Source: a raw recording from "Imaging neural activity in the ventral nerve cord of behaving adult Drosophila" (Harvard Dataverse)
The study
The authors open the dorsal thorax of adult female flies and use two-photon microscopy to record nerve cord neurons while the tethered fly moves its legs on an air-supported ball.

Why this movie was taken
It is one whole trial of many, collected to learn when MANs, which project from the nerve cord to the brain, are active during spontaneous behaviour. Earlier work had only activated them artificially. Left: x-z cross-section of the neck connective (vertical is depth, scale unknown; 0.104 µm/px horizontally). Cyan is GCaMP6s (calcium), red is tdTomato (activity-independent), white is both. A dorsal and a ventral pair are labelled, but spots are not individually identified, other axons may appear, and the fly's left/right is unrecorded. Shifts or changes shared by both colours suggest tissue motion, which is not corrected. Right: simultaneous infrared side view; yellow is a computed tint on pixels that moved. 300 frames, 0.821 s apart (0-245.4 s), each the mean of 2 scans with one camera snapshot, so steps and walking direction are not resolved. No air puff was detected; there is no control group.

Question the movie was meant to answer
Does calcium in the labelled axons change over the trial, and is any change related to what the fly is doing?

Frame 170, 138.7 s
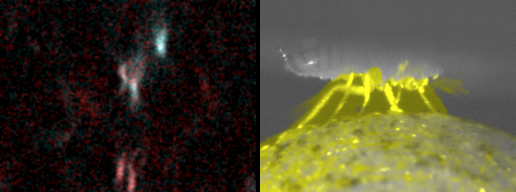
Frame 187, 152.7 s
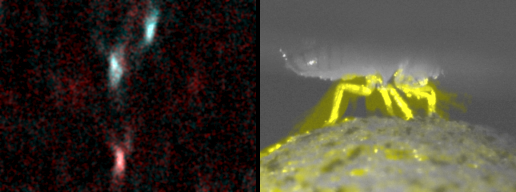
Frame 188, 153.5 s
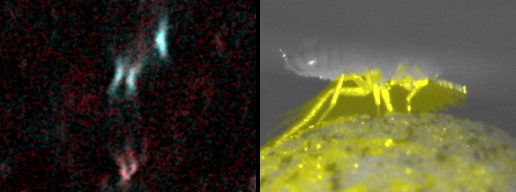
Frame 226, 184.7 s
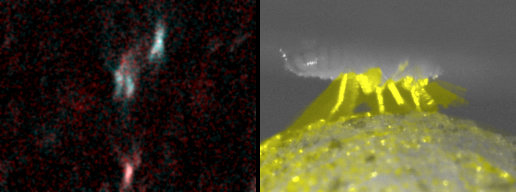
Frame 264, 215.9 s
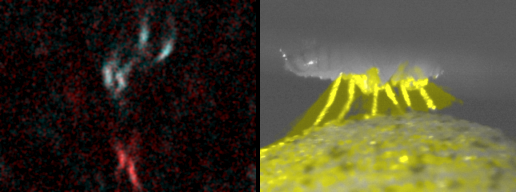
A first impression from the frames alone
MAN calcium collapses to its grooming level for about ten seconds while the fly keeps moving its legs and the ball. Seen: GCaMP6s is high in both axons near 160-161 s, sinks smoothly to about a fifth of tdTomato by 171-173 s, then dominates again at 174.8 s. tdTomato still marks both axons at 168.3 s. The legs and ball move extensively throughout the decline, and the ball slows only briefly at 174.0 s, as calcium returns. A similar lull occurs at 109-114 s. Known: these neurons were linked to backward walking by artificial activation, and other recordings report stronger encoding of ball pushing and backward walking than of forward walking. Inference: the neurons may be silent in one walking state and active in another, so the lulls could mark hidden switches of direction or effort that a movement index misses.

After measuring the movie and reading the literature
Moonwalker axons can fall quiet during walking
Twice in this trial the calcium signal in two axons running from the fly's nerve cord to its brain sank to the level seen while it stood and groomed, although the legs and ball kept moving, and both times it jumped back as the movement briefly faltered.

What could not be tested comes first: walking direction and pushdowns cannot be seen in one camera snapshot per 0.82 s, so the event that controls these axons is inferred.

What is seen: the fly grooms or stands for most of the first 14 s, then moves the ball almost continuously. Twice, at 109-114 and 164-173 s, both bright upper axons lose their calcium signal. In the longer lull the ratio falls from 1.44/1.19 to 0.19/0.18, matching grooming (0.21/0.19), then returns to 1.37/1.15. The structural colour stays steady. Averaging two scans, fixed contrast and gamma cannot create a lull lasting 12 frames in one colour only, and the mask follows the axons. Averaging does blur the order of events within a frame or two.

Movement is not identical in the lulls. Ball coverage stays high but is near its ceiling, and leg-area movement is slightly lower (0.425 against 0.452, p 0.013). Vigour may therefore contribute.

In the main movie 20 of 23 brief drops in movement are followed by a calcium rise, more than any of 270 time shifts gives and not explained by low starting level. Yet 7 of 18 large rises have no such drop, and only 2 of 7 long gaps without drops end in a lull. The rule is not established in the three other movies (5/7, 10/14, 6/13).

Fly 5 has two comparable lulls, both some seconds after air puffs. They lack the even movement of the main lulls and foreleg sweep changes the opposite way. Still, all four long lulls, in two flies, end at a drop in movement (joint chance about 0.02, defined after the fact), and the legs look planted as calcium returns. Fly 2's short bouts make its two movies weak tests.

The source paper reports that dMAN rises accompany six-leg pushdowns, and a later survey found weaker encoding of forward walking than of pushing and backward walking. The simplest account, at 0.6, is walking without pushdowns. The examples of near-baseline calcium during walking are what this trial adds; I found no passage showing them. The first reader was right that movement amount misses something, but a direction switch remains untested.

The deciding test is the archived optic flow: pushdowns predict no bimodal anterior-posterior ball rotation inside the lulls and one at each of the four exits; a direction switch predicts a sustained change of sign.

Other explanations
1) Walking-direction switch (the first reader's idea): 0.2. Streak angle does not differ (p 0.49), but its sign cannot be recovered, so not excluded. It overlaps with the favoured account, since pushdowns rotate the ball both ways. 2) Lower effort or smaller leg excursions: 0.15. For: lower leg-area tint in the lulls (p 0.013) and smaller foreleg sweep (0.38 vs 0.53). Against: sweep is larger in fly5 lulls (0.58 vs 0.48) and ball blur is unchanged. 3) Arousal or state change unrelated to leg events: 0.04. 4) Motion, focus, bleaching or display: 0.01; red steady, green recovers.

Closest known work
Nearest: PMC6197219 (opened), same dataset and neurons: dMAN rises mark pushdowns; left-right r = 0.96. PMC10076225 (opened), same group, OpGCaMP6f: MANs show more prominent encoding of pushing and backward walking and weaker encoding of forward walking. Together they predict that dMANs can be quiet in forward walking. What is left as new: within-trial examples where calcium reaches or nears the grooming/rest floor for 5-13 s of continuous walking, 4 lulls in 2 flies, each ending at a movement drop. PMC11446846 (opened): BRK ascending neurons arrest stepping; different cells. PMC7710706: search hit only, not opened.

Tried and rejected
Dip-triggered rise as a general rule: rejected (level-matched p 0.08, 0.55, 0.95 in the other movies; fly2_1818 passes circular shift, 2/270, only because walking is in bouts). An earlier definition gave 27 dips, 85% up, in the main movie. Within the main movie: 9/12 dips in the first half, 11/11 in the second. Even movement as the mark of a lull: main only. Foreleg reach: reversed in fly5. Ball-edge height: edge finder unreliable. Streak angle, coherence, sharpness: no difference. Decay as proof of silence: lull tau 2.9 s, grooming 2.2 s, first lull 5.7 s, fly2 rests 2.5-6.4 s, so compatible with silence, not proof. Fly5 running frames 36-48 average 0.53/0.55, above rest at 0.34/0.32, although lull frames by the normalised ratio reach rest (0.02-0.04 against 0.14). Fly5 post-puff calcium had no fixed pattern. Tissue motion at dips: red dips to 0.90/0.97 and returns to about 1.06 while green rises to 1.37, so motion does not explain the rise.

